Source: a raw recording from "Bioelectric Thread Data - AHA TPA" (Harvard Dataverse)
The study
Bioelectric threads are fibrin threads seeded with human iPSC-derived cardiomyocytes (WTC-GCaMP6f line), meant to carry excitation between pieces of heart tissue. The collection tests them between engineered tissues, alone under pacing, and as sutures in a perfused rat heart.

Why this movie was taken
It is one of repeated, non-independent trials on one preparation, two linear engineered heart tissues (upright bars) bridged by a thread (crossbar), at day 2 of coupling. Other trials paced one tissue; here the trigger channel recorded no stimuli. Left: raw fluorescence in grey (voltage dye di-4-ANEPPS, per the data dictionary). Right: -dF/F, 0-5%, black-purple-orange-pale yellow; the dye dims on depolarisation, so bright = depolarised. It shows 546 frames of 30 ms, each averaged from 1 ms frames, 0-16.38 s, the whole recording. The averaging limits fine timing. Change is against a 2 s running resting baseline, lightly smoothed and damped in dim areas. The 100x100-pixel image is enlarged 3x; um per pixel is unknown. Motion is not corrected: flicker at edges and texture can be movement, and glow beside tissue scattered light. Use of a contraction blocker is not recorded.

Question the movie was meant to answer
Without pacing, what electrical activity, if any, occurs in the thread and the two tissues, and how is it related in time and place?

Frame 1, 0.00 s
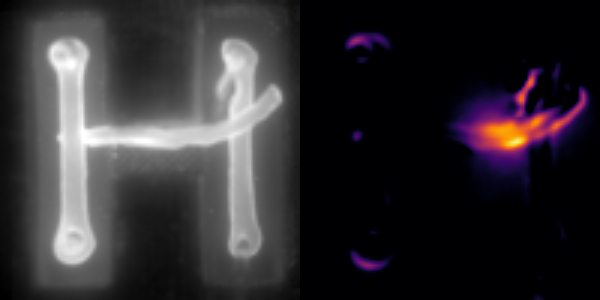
The preparation is two linear engineered heart tissues, each stretched between two end anchorages, bridged by a fibrin thread carrying human iPSC-derived cardiomyocytes. In such cells, spontaneous depolarisation can open sodium and calcium channels, and gap junctions pass the current to neighbouring cells. A wave can therefore cross the bridge only if cardiomyocytes form a continuous path along the thread and couple at both of its contacts. Two days after joining, that coupling may be incomplete. With no stimuli recorded, any beat must arise in the preparation itself, so the order in which the three parts fire will show where pacemaking sits and whether it spreads.

The recording opens with the thread apparently already partly depolarised: its half nearer the right tissue gives a strong di-4-ANEPPS signal reaching the crossing, while its half toward the left tissue is quiet. This could be a wave caught midway or activity confined to that segment; one frame cannot give origin or direction. Neither tissue shows depolarisation along its shaft. The crescents at the left tissue's ends, and the streaks on the thread's free tail and the small strand beside the right tissue, follow edges and probably include movement, so they are weak evidence of excitation there.

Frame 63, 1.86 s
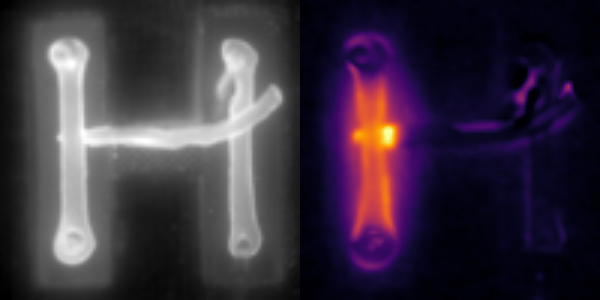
The right tissue completes a beat handed on by the thread, and the left tissue then starts a new one. The thread's active half had largely repolarised by about 0.15 s, just as di-4-ANEPPS reported depolarisation in the right shaft on both sides of the crossing. From there it spread outward, reaching the lower anchorage by about 0.4 s; by 0.63 s that end was already recovering. So the opening activity was not confined to the thread. The order fits conduction through the crossing, probably by gap junctions, though one pairing could be coincidence. Bright rims at both ends probably include contraction.

After about a second of rest, the left tissue fires at about 1.65 s. Cells in the shaft just below the thread contact depolarise first, and the wave spreads toward both anchorages, passing the contact without an obvious pause. The thread's first segment fires only at about 1.81-1.84 s, roughly 0.1 s after the shaft beside it, and forms the strong spot seen at 1.86 s. Spontaneous cells near the contact therefore probably paced this beat, with the thread following. The rest of the thread and the right tissue remain near rest.

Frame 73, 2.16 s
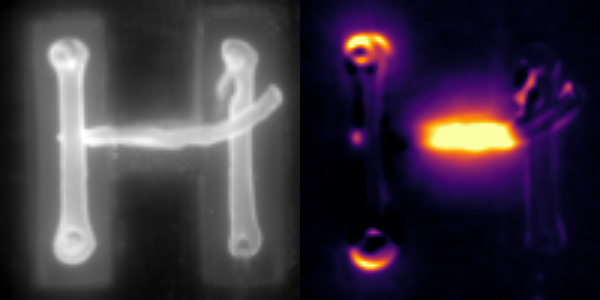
The left tissue's beat has entered the thread, whose cardiomyocytes are carrying it toward the right tissue. From the contact, the di-4-ANEPPS front advances at a nearly steady pace, reaching the edge of the crossing in about 0.3 s without an obvious stall. That is the pattern expected of cells regenerating the action potential one after another, probably through gap junctions. Behind the front, the thread beside the left tissue starts recovering by about 2.07 s, so a discrete wave travels along it.

The thread stub beyond the left tissue also fires and fades, so cells there respond too. The left shaft has largely recovered, while bright crescents and dark margins probably mix late depolarisation at the anchorages with contraction. The opening frame looked much like this one, so it probably caught an earlier wave midway. Since the thread began after the shaft beside it, the left tissue leads and the thread follows in this beat; the right tissue has not yet fired.

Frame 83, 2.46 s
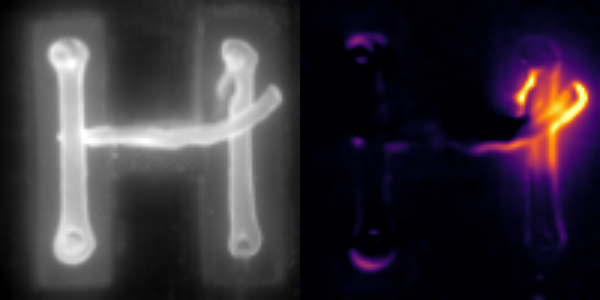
The thread's wave has now excited the right tissue, completing a left tissue–thread–right tissue sequence. The depolarised segment shrinks from its left end as cells there repolarise, while excitation moves onto the crossing and into the free tail by about 2.31 s. Only around 2.40–2.46 s does di-4-ANEPPS report clear depolarisation in the right shaft, spreading from the crossing toward both anchorages while the lower shaft is still near rest. Entry at the crossing would produce that two-way spread, and a second thread-then-right-tissue sequence makes coincidence less likely.

The front reached the crossing's edge near 2.16 s, so the tissue's response lags noticeably. Probably the few cells at a young junction must charge a larger mass of coupled muscle, but the overlying thread hides the exact moment of entry. Contraction probably contributes to the bright tail rim, side strand and lingering lower thread edge. The left tissue has not refired.

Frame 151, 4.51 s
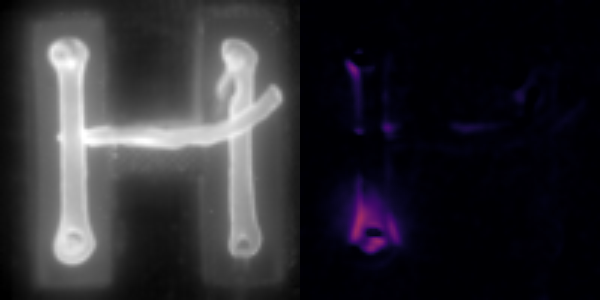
The left tissue is starting its next beat, this time just above its lower anchorage, about 2.8 s after the previous one began. By 4.51 s the di-4-ANEPPS signal there has spread beyond the edges into a diffuse glow reaching up the lower shaft, while the thread and right tissue remain near rest. The previous beat began just below the thread contact, so more than one group of left-tissue cells probably depolarises spontaneously, and whichever reaches threshold first recruits its neighbours. The weaker signal at 4.18 s follows the anchorage's edges and hardly changes until the glow appears, so it fits movement better than slow early depolarisation. An ascending front would settle the origin.

Before this, the right tissue completed its beat: by 2.80 s excitation had reached its lower anchorage while the shaft near the crossing had recovered, confirming spread away from the thread. No return wave followed. The thread's lingering signal switched from its lower to its upper edge, as expected of relaxation movement rather than prolonged depolarisation.

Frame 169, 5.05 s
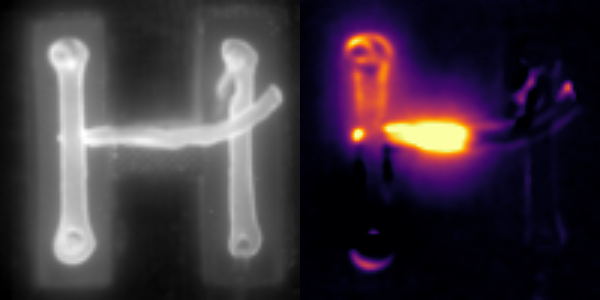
The left tissue's own pacemaker has driven this beat into the thread. The ascending front awaited in the last note appeared: from just above the lower anchorage, depolarisation climbed the lower shaft and reached the contact by about 4.69-4.78 s. The upper shaft beside the contact and the first thread segment followed at about 4.82-4.84 s, so the contact did not start this beat, unlike the first one, which arose just below it.

The wave split there, spreading to the upper anchorage and, by 5.05 s, beyond the thread's midpoint at a fairly steady pace. The shaft's front may have slowed slightly across the contact, by roughly 0.05 s at most; the thread's cells may briefly draw current away, although their own strong, slightly later signal and the smoothing make this uncertain. Meanwhile the lower shaft had largely repolarised by 4.87-4.96 s.

The thread's stronger signal need not mean larger action potentials, since non-responding dye can dilute the fractional change in tissue. The right tissue has not fired; signals on its strand and the free tail are probably tugging by the contracting left tissue.

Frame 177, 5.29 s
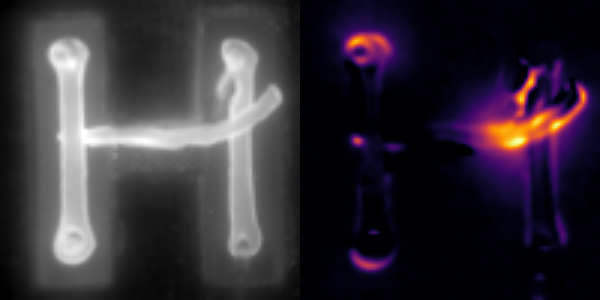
The thread has delivered this beat to the crossing, but the right tissue still shows no clear depolarisation along its shaft. The thread's cells keep regenerating the action potential: the di-4-ANEPPS front reaches the crossing's edge by about 5.17-5.20 s, while recovery advances behind it from the left contact. A mid-thread site stays visibly depolarised for only about 0.2 s.

The front then continues over the tissue at nearly its earlier pace, passing above the shaft at about 5.22 s and entering the base of the free tail by 5.29 s; the tail's bright rim still includes movement. The thread itself is therefore not stalling here. The muscle beneath and beside it has not answered yet, and the faint edges on the right shaft match movement or scattered light better than firing. The previous beat also lagged here, so delayed entry may be a property of this young contact, probably because its coupled muscle draws much of the thread's current.

The left tissue repolarises in activation order: the upper shaft recovers by 5.26 s, with its upper anchorage still fading. No return wave has entered it.

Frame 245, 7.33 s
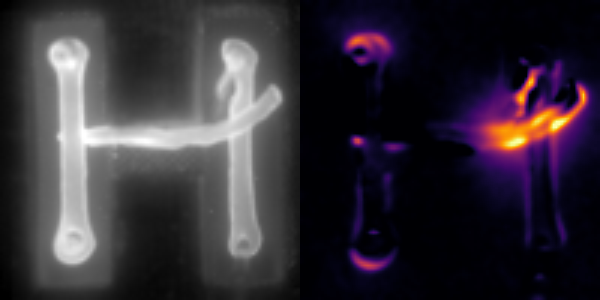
The left tissue's lower-end pacemaker has driven another beat through the same route, after a shorter wait. Before that, the right tissue completed the preceding beat: by 5.62 s di-4-ANEPPS reported depolarisation along its lower shaft and at its upper anchorage, and most of the shaft had recovered by 5.98 s. The left tissue stayed near rest, so that beat did not return; recently fired thread cells may still have been refractory.

By 6.64 s the left lower shaft was depolarised to just below the contact, and by 7.00 s the wave occupied the upper shaft and proximal thread, supporting the lower-end origin in a second beat. It is now at the crossing, matching the state 2.04 s earlier, with the right shaft again lagging. The preceding interval at this site was about 3 s. Since the sequence and its timing look preserved, the irregularity probably lies in when the pacemaker cells reach threshold, rather than in failed conduction along the thread.

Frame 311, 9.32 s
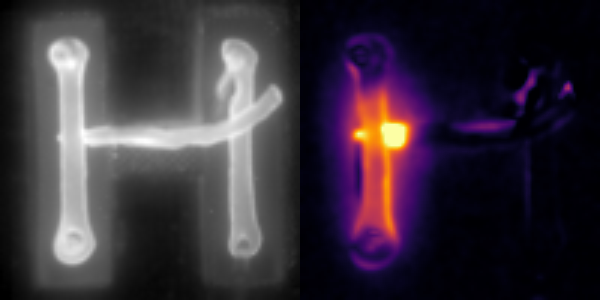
The left tissue has launched its next beat, after the previous one ran to completion in the right tissue. By 7.66 s di-4-ANEPPS reported depolarisation in the right shaft on both sides of the crossing; by 7.99 s most of that shaft had recovered, leaving anchorage signals that probably mix late activation with contraction. Neither tissue's shaft then fired for about a second. So the right tissue again behaved as a follower: it received the thread's wave, sent none back and produced no beat of its own.

The new beat began at about 9.07 s in the shaft just below the contact, first along the margin facing the thread, and spread toward both anchorages. It resembles the 1.65 s beat and differs from the two ascending beats between them. By 9.32 s most of the shaft is depolarised, both anchorages are still weak, and the first segment of thread has fired. The thread's upper-edge streak is detached from the front and was present during rest, so it is probably movement. Starts roughly 2.8, 2.0 and 2.6 s apart, from at least two sites, suggest immature pacing shared by competing cell groups rather than one dominant node.

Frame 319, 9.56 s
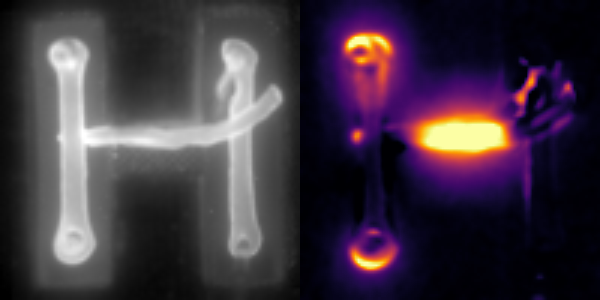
The left tissue's beat, which began just below the contact, is being carried along the thread. The shaft recovers in the order it fired: first just below the contact, at about 9.43 s, then the lower end near 9.5 s, and the upper shaft last, while both anchorages still signal. Each part of the shaft stays depolarised for about 0.3 s, so recovery simply follows activation outward from the start site. Contraction, which probably darkens the shaft's edges, could distort the details.

Thread conduction appears unchanged: the front advances without an obvious stall almost to the crossing, while the segment near the contact repolarises after 9.47 s. Successive cells evidently regenerate the signal wherever the tissue's beat began. The right shaft remains unexcited; its edge streaks are probably movement.

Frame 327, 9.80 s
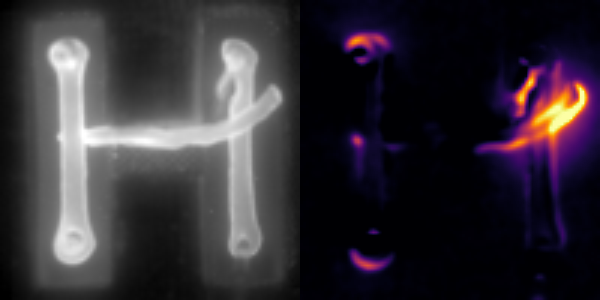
The thread's cardiomyocytes have carried this beat through the crossing and into the free tail, and the right tissue is only now beginning to respond. The di-4-ANEPPS front reaches the crossing's edge by about 9.59 s, passes above the shaft at about 9.63 s, and runs up the tail from 9.69 to 9.76 s, keeping close to its earlier pace. Recovery follows behind it, leaving only a thin streak on the thread's lower edge that is probably movement.

The thread's own path past the tissue therefore works without a stall. The shaft beside the crossing reaches about half its signal only at 9.76-9.80 s, some 0.15 s after the thread above it. Travel along the muscle would account for perhaps half of that, so the rest probably lies in sideways transfer from a few thread cells into a larger muscle mass, although scattered light from the tail blurs the first moments.

The left shaft has recovered and has not been re-excited; its fading anchorage crescents fit late repolarisation plus relaxation.

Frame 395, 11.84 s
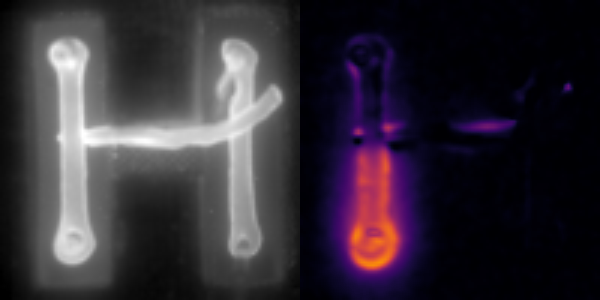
The left tissue's lower end has started another beat, after the last one finished in the right tissue. That beat spread from the crossing along the right shaft and reached the lower end at about 10.0 s. By 10.13 s di-4-ANEPPS reported strong depolarisation in the lower shaft and anchorage, weaker just below the crossing, where cells had fired first. The right shaft had largely recovered by 10.49 s and sent nothing back.

After more than a second with both shafts near rest, the left shaft just above its lower anchorage begins to depolarise at about 11.6 s; the weak edge signal at 11.51 s is probably movement. By 11.84 s the whole lower shaft is depolarised up to the contact, while the upper shaft shows only faint edges. This is the third start from that end, against two from just below the contact, so the lower end is the more frequent but not the only pacemaker.

The thread has not visibly conducted this beat yet: its streak near the crossing is detached from the front, paired with a dark lower edge, and probably reflects tugging by the contracting left tissue.

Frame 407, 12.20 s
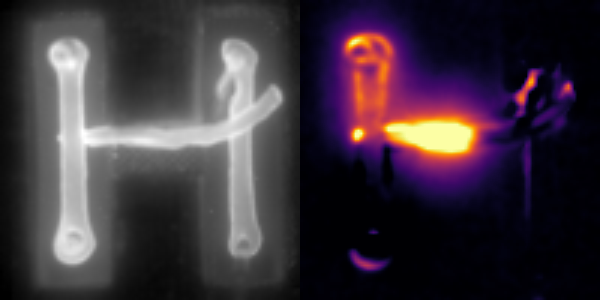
The left tissue's beat passes the thread contact and divides between the upper shaft and the thread. The di-4-ANEPPS front climbs from just above the anchorage at about 11.6 s to just below the contact by about 11.8 s. It crosses the contact a little more slowly, by perhaps 0.05 s, and the upper shaft and first thread segment then fire almost together at about 11.95 s. The lower shaft recovers from its anchorage meanwhile because its action potentials, about 0.3 s long, have run their course; the front itself has not stopped.

Entry from the shaft into the thread takes about 0.15 s, much as in earlier beats, and perhaps 0.1 s more than ordinary travel over that distance. Probably the cells at the young contact must charge both the upper shaft and the thread; weakly coupled cells there could do the same. The stub and contact edges brighten beforehand, though paired dark edges indicate movement too.

The wave then runs steadily to beyond mid-thread and reaches the upper anchorage by 12.20 s. The right tissue has not clearly fired: its edge streaks appeared by 11.96 s, before the thread conducted, so they are probably tugging.

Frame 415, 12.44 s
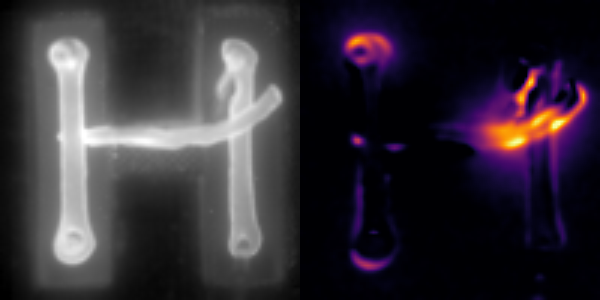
The thread has brought this beat to the crossing and excited its tail region, while the right shaft is still waiting. The small delay at the left contact did not weaken onward conduction. The thread's di-4-ANEPPS front runs to the crossing's edge by about 12.29-12.32 s, passes above the shaft at about 12.35 s, and enters the base of the tail by about 12.41 s without pausing, although the bright tail rim includes movement.

Behind it, the thread's cells recover in the order they fired. Repolarisation travels at about the same pace as activation, so each site stays depolarised for roughly 0.21-0.23 s, from the left contact to the crossing. The fade looks more abrupt before the crossing mainly because the fractional signal is smaller there. The unexcited right tissue therefore does not visibly shorten its neighbours' action potentials, even if it draws some of their current. The right shaft shows only faint edges, not firing.

The left upper shaft recovers from the contact outward, leaving its anchorage last, in the order it fired. No wave returns to it.

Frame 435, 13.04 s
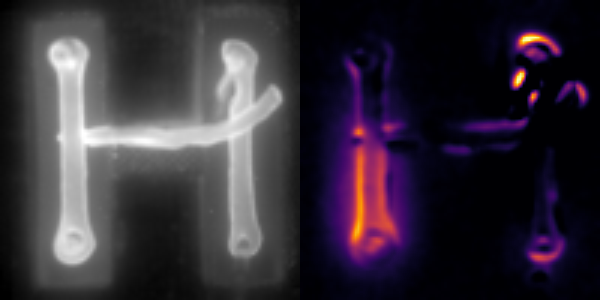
The left tissue has fired again early, about 1.25 s after its last beat began, while the right tissue was finishing the previous one. The new di-4-ANEPPS signal appears at about 12.8 s midway along the lower shaft, first along the margin away from the thread, with the anchorage still weak. By 13.04 s it reaches both the anchorage and the contact. This is a third start site, between the lower end and the spot just below the contact, though contraction could skew the pattern. Probably other cells reached threshold first, by automaticity or an afterdepolarisation. No returning front crossed the thread, making re-entry from the right unlikely; its streaks follow edges.

The right tissue's entry is directly visible. The thread passed above the shaft at about 12.35 s and its tail fired by 12.5 s; the shaft on both sides of the crossing followed at about 12.5 s and the lower anchorage by about 12.75 s, with recovery following outward. This supports slow sideways transfer. The early left beat has yet to clearly enter the upper shaft or thread, so it will test how well the contact has recovered.

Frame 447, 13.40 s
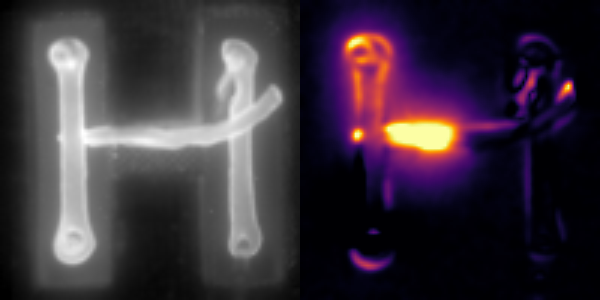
The left tissue's early beat passes the thread contact, so the tissue and thread recover enough within about 1.25 s to conduct again. The shaft just below the contact depolarises at about 12.97 s, the upper shaft beside it at about 13.1 s, and the first thread segment at about 13.19 s. Entry into the thread thus takes roughly 0.2 s, slightly longer than the 0.15-0.17 s of most earlier beats, as incomplete recovery would produce. Di-4-ANEPPS shows the upper shaft ahead of the thread, as in the first beat, so sideways transfer into the thread may simply be the harder step.

The front then reaches about mid-thread by 13.40 s, and the upper anchorage fires. The middle of the lower shaft recovers by 13.16-13.22 s, before its anchorage, which supports a mid-shaft start, though contraction darkens those edges. The right tissue has recovered from its last beat; its faint edge lines probably reflect movement. Its slower junction still has to meet this early wave.

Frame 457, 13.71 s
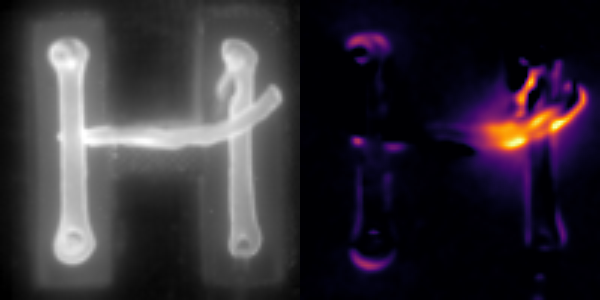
The thread has carried the early beat to the crossing, so its cells had recovered excitability after only about 1.25 s, though perhaps not completely. The di-4-ANEPPS front takes about 0.36 s from the left contact to the crossing's edge, against about 0.33 s in every earlier beat, a small slowing of some 8%. In paced engineered heart tissues, too, conduction slows as the interval shortens [PMC13710728]. A mid-thread site stays depolarised for slightly over 0.2 s, no shorter than before, so the action potential shows no measurable rate shortening here.

The front then moves on above the shaft at about 13.61 s and up the tail, while the segment before the crossing recovers in turn behind it; tugging may add to the tail's bright rim. The right shaft shows only edge streaks, so its slower junction remains untested by the early beat. The left upper shaft has recovered, leaving a fading anchorage, and no wave returns to it.

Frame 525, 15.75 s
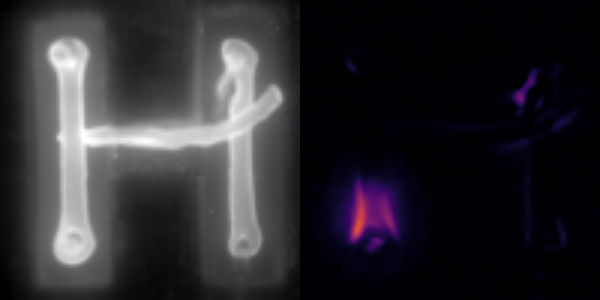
The right tissue followed the early beat, so its slow junction also recovers within about 1.25 s and every left beat seen to completion has crossed. The shaft beside the crossing fired at about 13.80 s, 0.19 s after the thread above it rather than the usual 0.16-0.17 s. From the thread's first segment to the right shaft the passage took about 0.61 s, against 0.54-0.56 s in earlier beats, so the chain conducts early beats slightly more slowly. By 14.04 s di-4-ANEPPS reported depolarisation along the right shaft and at its upper anchorage; by 14.40 s most of the shaft had recovered, and nothing returned through the thread.

After a rest, the left tissue starts again. Cells just above its lower anchorage depolarise from about 15.65 s, and by 15.75 s the lower shaft is depolarised partway to the contact while the anchorage stays weak. The faint signal before this, from about 15.4 s, kept to the edges and stayed level, so it fits movement or a shifting baseline better than slow pacemaker depolarisation. The wait of about 2.8 s after the early beat may mean that beat reset the pacemaker, or only its usual irregularity.

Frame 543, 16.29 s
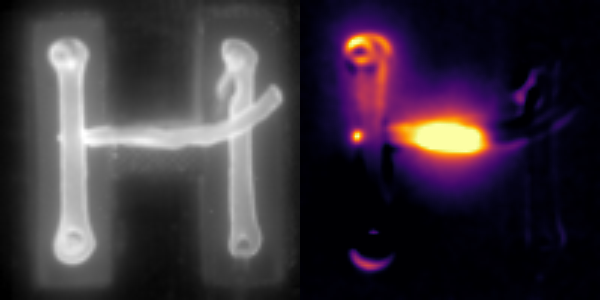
The left tissue's cells have started a beat just above the lower anchorage, and the wave is now crossing the thread. Di-4-ANEPPS signal spreads both ways from that site, filling the anchorage by 15.84-15.93 s while climbing to the contact, which supports the proposed pacemaker position.

The wave passes the contact with the usual short lag: the shaft just below fires at about 15.87 s, the upper shaft beside it at about 16.0 s, and the first thread segment at about 16.03 s. This entry time of about 0.16 s, now after a long rest, matches the earlier unhurried beats. So the lag does not depend on incomplete recovery, although the early beat showed that recovery can lengthen it. Current-hungry or weakly coupled cells at the junction remain the likely cause. The upper anchorage's crescent appears before its shaft fires, so it probably begins as tugging.

Past the contact, the thread's cells carry the front steadily to about two-thirds of the way across, recovering behind it. The right tissue remains unexcited and, with about 0.1 s left, its usual delayed response would probably fall outside the recording. In every beat followed, the left tissue led and the right followed.

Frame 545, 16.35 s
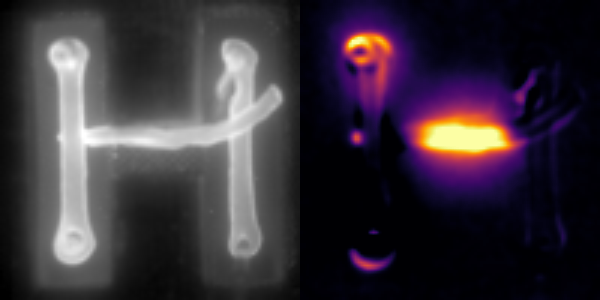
The thread's cardiomyocytes carry the last beat almost to the crossing before the recording ends, so whether it enters the right tissue is unknown. The di-4-ANEPPS front keeps moving at its usual pace while the segment nearest the left contact repolarises behind it, as expected of a travelling action potential. The left upper shaft recovers from the contact outward and the stub fades, while the upper anchorage stays bright, probably from late depolarisation plus contraction. The right shaft shows only faint edge streaks, probably tugging.

Without pacing, then, the left tissue drove this preparation. All six of its beats followed to the end excited the thread and then the right tissue, despite changing start sites and irregular intervals of about 1.25-2.8 s. No return wave or independent right-tissue beat occurred in this recording. Transfer takes about 0.15 s at each contact, roughly 0.1 s more than plain travel would need, which suggests functional but still limited coupling at day 2, probably through gap junctions. This recording cannot show whether transfer also works in reverse.

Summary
The left tissue acts as pacemaker, the thread as conductor and the right tissue as follower. Cells in the left tissue's lower half depolarise spontaneously, but not always the same ones: four beats began just above the lower anchorage, two just below the thread contact and one midway. The wave reaches the contact and enters the thread about 0.15 s later, while the upper shaft fires at about the same time or slightly before. Thread cardiomyocytes regenerate it to the crossing in about 0.33 s, probably through gap junctions, and it runs on into the free tail without stalling. The right shaft beside the crossing fires about 0.16 s after the thread above it, then excitation spreads toward both anchorages.

The recording opens with a wave already in the thread (0 s), followed by right-tissue firing from about 0.12 s. Left-tissue beats then began at about 1.65, 4.45, 6.45, 9.07, 11.6, 12.8 and 15.65 s, at intervals of about 1.25-2.8 s. The first six reached the right tissue, including the early 12.8 s beat. The last was still in the thread at 16.35 s. Rim and anchorage signals are partly contraction.

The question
The movie clearly answers what fires and in what order: without recorded stimuli, spontaneous waves ran from left tissue to thread to right tissue. The best evidence is 1.65-2.80 s, 4.45-5.62 s (5.05 s shows the thread front with the right shaft unexcited) and 11.6-12.75 s, where right-tissue entry is visible. At 13.04 s the left tissue fires anew while the right finishes the previous beat.

It answers the rest only partly. No return wave or independent right-tissue beat occurred in this recording, but that is not a fixed property of the preparation: in another unpaced trial (2022-04-07-033) one beat began in the right tissue, crossed the thread in reverse and excited the left. Frequent driving from the left may have suppressed the right tissue's own pacemakers here. Exact entry is blurred by movement, the overlying thread and averaging.

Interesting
1. The wave loses roughly 0.1 s at each contact beyond ordinary travel time (11.82-11.97 s on the left, 12.35-12.51 s on the right, similar in other beats and in a paced trial), while the thread itself conducts steadily. A few cells may be charging a large muscle mass, or coupling may be weak. I am fairly sure of the delays, less of the cause. Unaveraged mapping with a contraction blocker, paced from each side and repeated on later days with connexin-43 staining, could separate these.

2. The early beat travels slightly slower: from the thread's first segment to the right shaft it takes about 0.61 s (13.19-13.80 s), against 0.54-0.56 s otherwise, with no measurable shortening of the thread's action potential. Incomplete recovery after 1.25 s could explain this. Confidence is moderate, since it is one beat and about two frames. Premature stimuli at decreasing intervals, mapped at full frame rate, would show whether the thread or the contacts fail first.

3. Start site and timing vary (1.65 and 9.07 s just below the contact; 4.45, 6.45, 11.6 and 15.65 s just above the anchorage; 12.8 s between them and early). Competing pacemaker groups could explain this, with an afterdepolarisation possible for the early beat. Confidence is high for the varying site and timing, low for the cause. Longer blocked recordings with simultaneous GCaMP6f calcium imaging, and If or calcium-release inhibitors, could distinguish them.

